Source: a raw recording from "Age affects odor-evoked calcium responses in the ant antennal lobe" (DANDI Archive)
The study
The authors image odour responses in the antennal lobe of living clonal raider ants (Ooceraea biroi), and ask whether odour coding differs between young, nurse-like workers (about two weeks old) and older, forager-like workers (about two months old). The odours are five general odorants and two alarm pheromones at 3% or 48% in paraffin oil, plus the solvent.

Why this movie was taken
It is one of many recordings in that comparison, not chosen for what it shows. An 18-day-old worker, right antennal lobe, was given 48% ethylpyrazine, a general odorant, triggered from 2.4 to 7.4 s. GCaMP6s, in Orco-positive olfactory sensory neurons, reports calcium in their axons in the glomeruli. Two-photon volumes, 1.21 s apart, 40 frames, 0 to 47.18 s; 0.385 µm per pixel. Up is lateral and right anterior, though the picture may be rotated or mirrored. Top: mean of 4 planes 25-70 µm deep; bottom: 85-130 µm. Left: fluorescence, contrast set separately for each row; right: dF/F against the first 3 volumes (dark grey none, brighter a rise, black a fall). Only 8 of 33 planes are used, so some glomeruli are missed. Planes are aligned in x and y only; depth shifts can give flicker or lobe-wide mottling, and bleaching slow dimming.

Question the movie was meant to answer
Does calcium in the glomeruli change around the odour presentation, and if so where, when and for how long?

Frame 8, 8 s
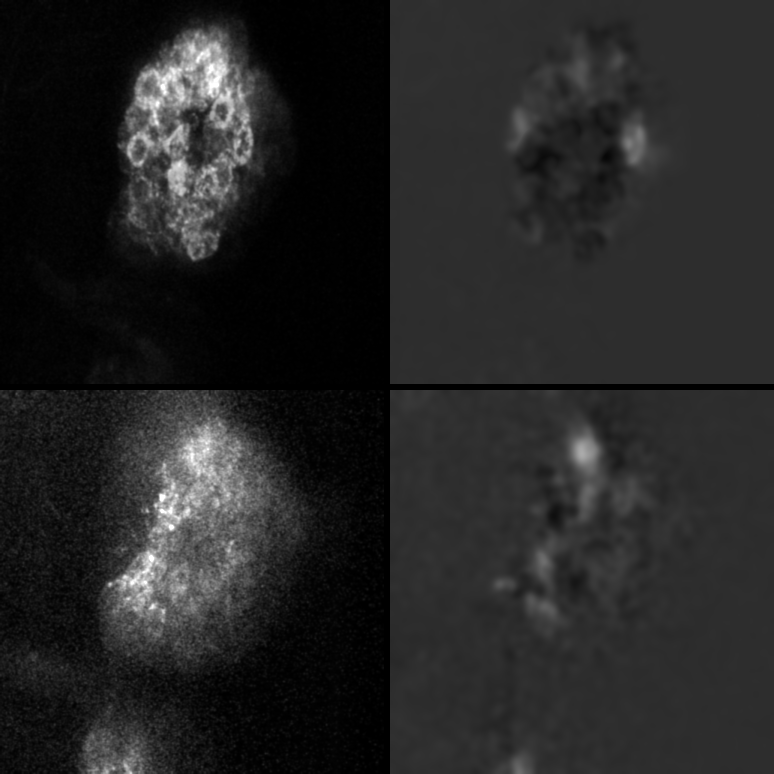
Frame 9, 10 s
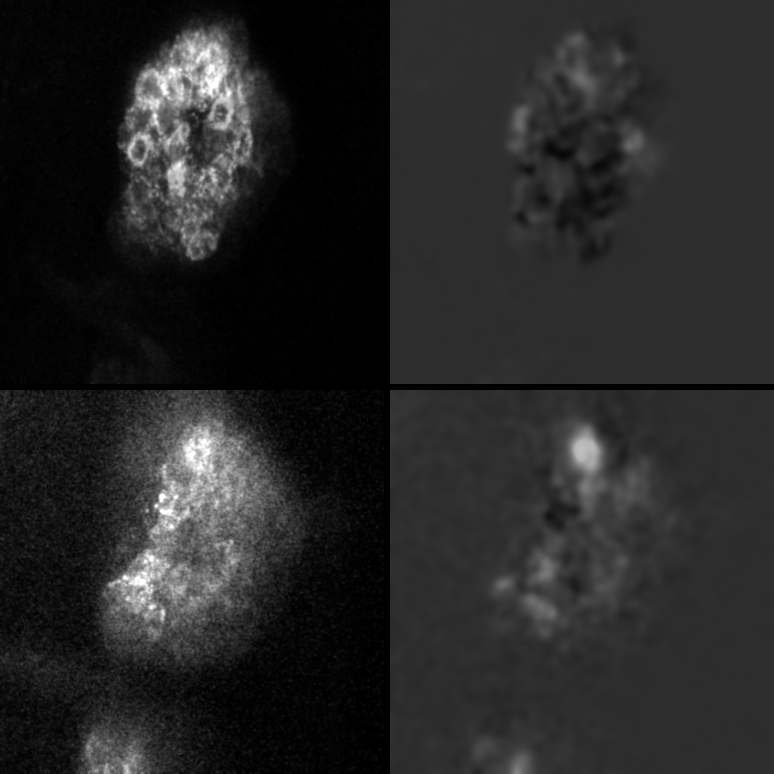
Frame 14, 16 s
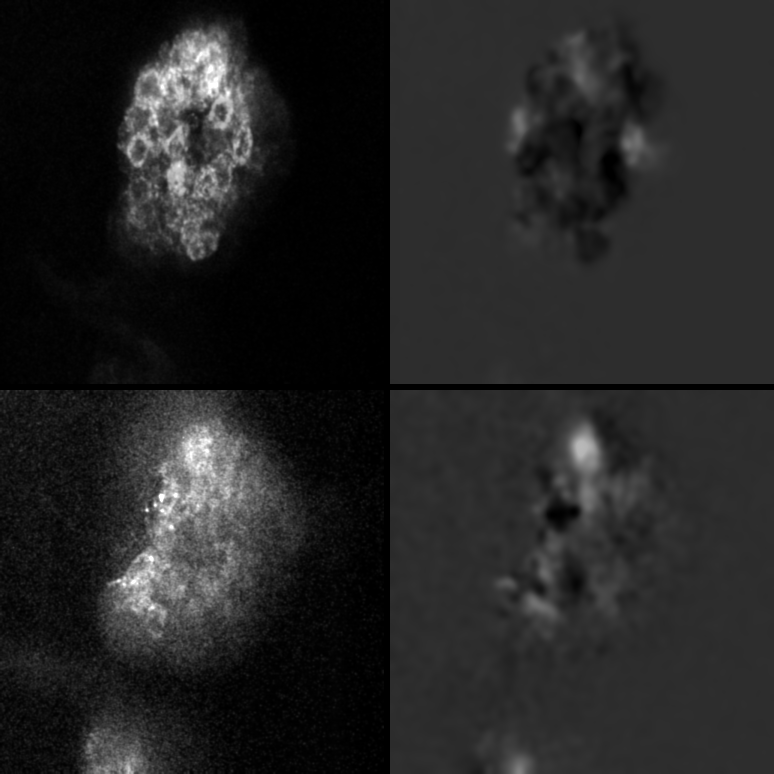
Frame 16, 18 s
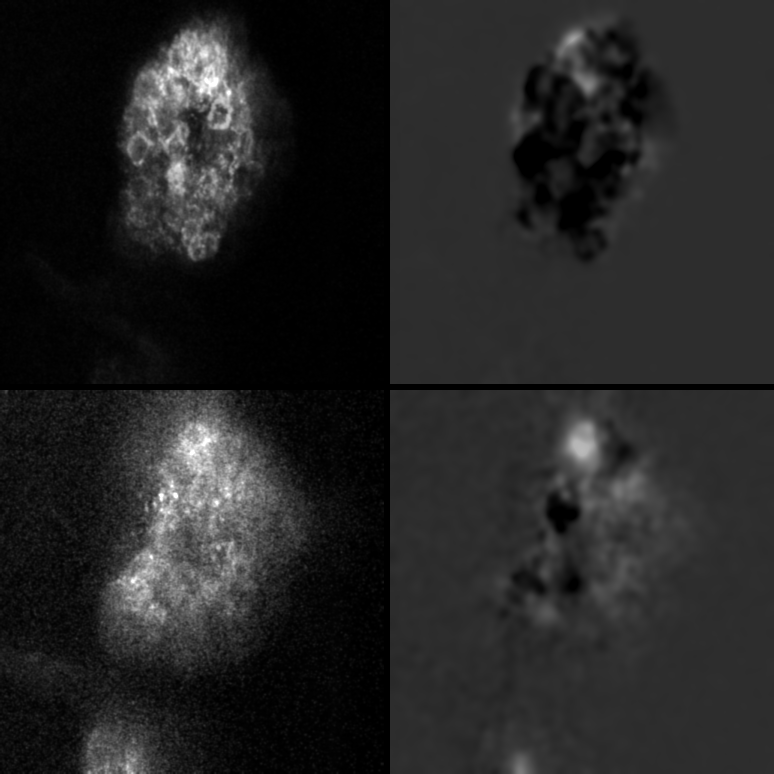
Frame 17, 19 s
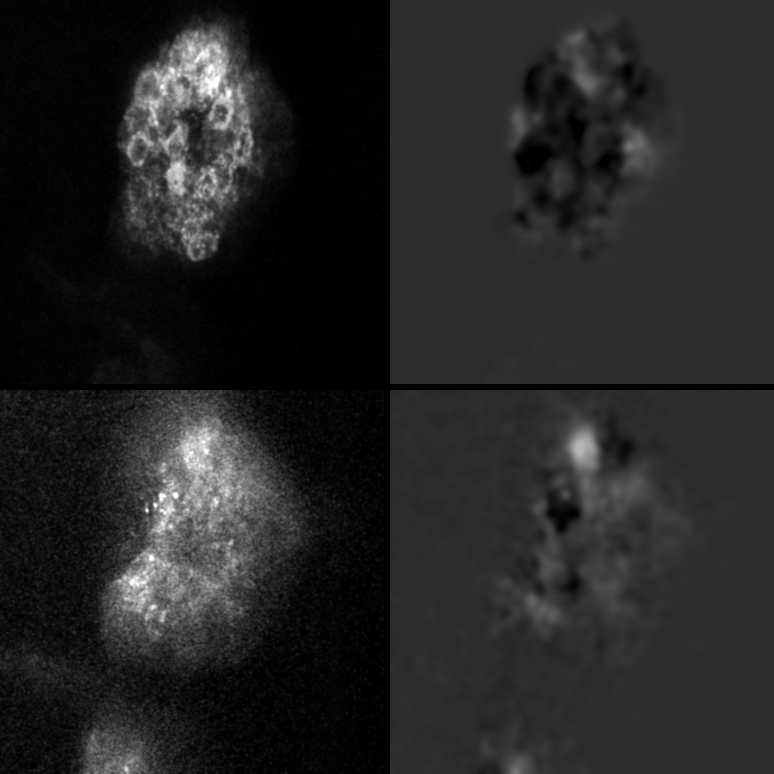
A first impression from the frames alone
Sensory axon calcium outlasts a 5 s odour by tens of seconds in one glomerulus. Seen: a glomerulus-sized rise appears at about 6 s, peaks near 90% at 11-12 s, after the nominal odour end at 7.4 s, is still about 50% at 24 s, and is under 10% by 47 s. It passes both large brain jolts without a matching step. Established: GCaMP6s decay of a second or a few cannot alone hold this. Inference: ethylpyrazine may linger at the antenna, the axons may keep firing, or terminals may clear calcium slowly. The notes report the duration but leave the cause open. If neural, the first relay would hold an odour trace long after the stimulus.

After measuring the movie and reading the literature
Ant smell signal fades long after puff
In one young ant, in both of two trials, the calcium signal in one cluster of smell-nerve endings rose with a strong 5-second puff of ethylpyrazine and took about half a minute to fade; whether odour lingered at the antenna or the nerve endings stayed active was not tested.

Nothing available tests why this signal lasts: no vapour record, antennal recording, solvent trial or dose series. What can be settled is whether it is real and where.

When an odour reaches an ant's antenna, sensory neurons carry the signal to glomeruli, where GCaMP6s reports calcium in their endings. One compact deep spot rises from about 6 s after a pulse of 48% ethylpyrazine triggered at 2.4-7.4 s, peaks at 91% at 12 s, is at 46% at 24 s and 2% at 47 s. It falls with a time constant near 20 s, not lost by ring or bleaching correction, with no step at the jolts.

Depth drift is the main worry: the deep planes lose their baseline texture and never regain it, though the spot does return. In the same ant's second ethylpyrazine trial, where drift explains 1% of the trace against 20% here, the same spot peaks at 95% and fades with a time constant near 23 s. The count is 2 of 2 ethylpyrazine trials and 0 of 1 propionic acid trial, in one ant. The glomerulus could not be matched in other ants.

A grid over the lobe favours the first reader on place: only 3 of 28 responding deep discs take 12 s or more to fall to half, two of them on this spot, against a median of 6.7 s. Another ant has many slow responses but drifts. Averaging four planes may merge stacked glomeruli and distort amplitude; it cannot easily make an odour-specific rise in both trials.

The late peak is mostly lag. Onset comes 3-4 s after trigger, and the authors average frames 9-14 for the peak, so the pulse at the antenna probably ended near 11 s. A long tail remains that an assumed 2 s indicator decay cannot make.

I favour, at about one half, strong odour lingering in the apparatus or on the antenna and driving the most sensitive axons longest. Adsorbing odorants have been measured leaving an olfactometer after a pulse. Against this, larger responses did not significantly last longer, and most regions fell faster. Continued firing or slow calcium handling in these endings stays open.

The source paper plots six alarm-related glomeruli, which by its text do not respond to ethylpyrazine, and notes slow decline only for 3-hexanone in one glomerulus with age. The nearest paper opened shows prolonged calcium in fly sensory axons with verified pulses. What is new is an ant case with a longer tail, resting on one animal.

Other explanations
1. Sensory neurons keep firing after the odour has gone. For: the long tail is largely local to one glomerulus and repeats; prolonged ORN-axon calcium occurs in Drosophila with near-rectangular PID-checked pulses (PMC5960692). Against: nothing separates it from residual odour seen by a more sensitive receptor. About 0.2.
2. Slow calcium clearance or accumulation in these terminals. For: the same locality; ORN terminal calcium departs from antennal firing in flies (PMC6581506, sustained stimuli). Against: other terminals in the trial fall faster, which needs a special property here. About 0.15.
3. GCaMP6s decay alone. Against: poor fit with an assumed 2 s kernel, faster regions share the sensor; slow decay at high calcium is not formally excluded and no GCaMP6s figure was obtained from the paper opened. About 0.05.
4. Depth drift. For: strong in main, explains up to 20% of the trace. Against: 1% in the repeat, which has the same spot; propionic acid has none. Below 0.05 as main cause, though amplitude and tau may be distorted.
5. Bleaching or neuropil spill: tail survives both corrections. Below 0.02.
6. Air-puff or solvent response: no rise with propionic acid at this site, but no solvent trial. About 0.02.

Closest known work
Nearest opened: PMC5960692 (passages): Drosophila ORN axons show 'prolonged' calcium outlasting odour, with PID-checked pulses. Differs: fly, dilute odours, most positive responses back to baseline within a 20 s recording. Left as new: an ant, ethylpyrazine, one repeatable glomerulus and a tail of about 30 s, with cause unknown.
PMC11265976 (opened): same dataset, method and odour; slower decline only for 3-hexanone in PGb with age; this tail not discussed.
PMC6581506 (opened, passages): ORN terminal calcium sustained although firing adapts; sustained stimuli, not a clear ORN tail after one pulse.
PMC3715246 (opened, passages): adsorbing odorants recovered after the pulse ends; no ethylpyrazine, no animal, 60 s pulse.
PMC3499765 (opened, passages): OSN dynamics depend on receptor type, PID-checked; pulses of 2 s or less.
PMC10060165 (opened, passages): no GCaMP6s half-decay figure in the passages returned.
PMC13733831 (opened, abstract only): spontaneous OSN calcium in ant pupae, not odour tails.
The group's 2023 paper (ref 18 of the source) was not reached; PMC10334690, an id I recalled, is not in the collection.

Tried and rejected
Focus drift as sole cause: rejected. Could projection, averaging or excerpting make it? The panels average 4 planes 15 µm apart from 8 of 33, with x-y alignment only: this can mix glomeruli above one another, misstate amplitude and miss or truncate a glomerulus drifting through planes, so 'one glomerulus' means one compact spot; it does not by itself make a rise locked to one odour in both trials. The 47 s recording ends before full return in the repeat. Bleaching and neuropil: corrected, tail stays. Indicator-only kernel: poor fit, 2 s assumed. A 24-30 s box with a 2 s kernel also fits poorly (rms 0.17-0.22), so lingering odour would have to fade gradually. Against my reading: no significant peak-to-decay relation. My first wording that tails are common was too wide: 3 of 28 discs. Deep response in rec_16044724 that never decays: not used, drift (correlation 0.54). Propionic acid as delivery comparator: too noisy and drifting. Ten searches used; no ant paper on the tail found.

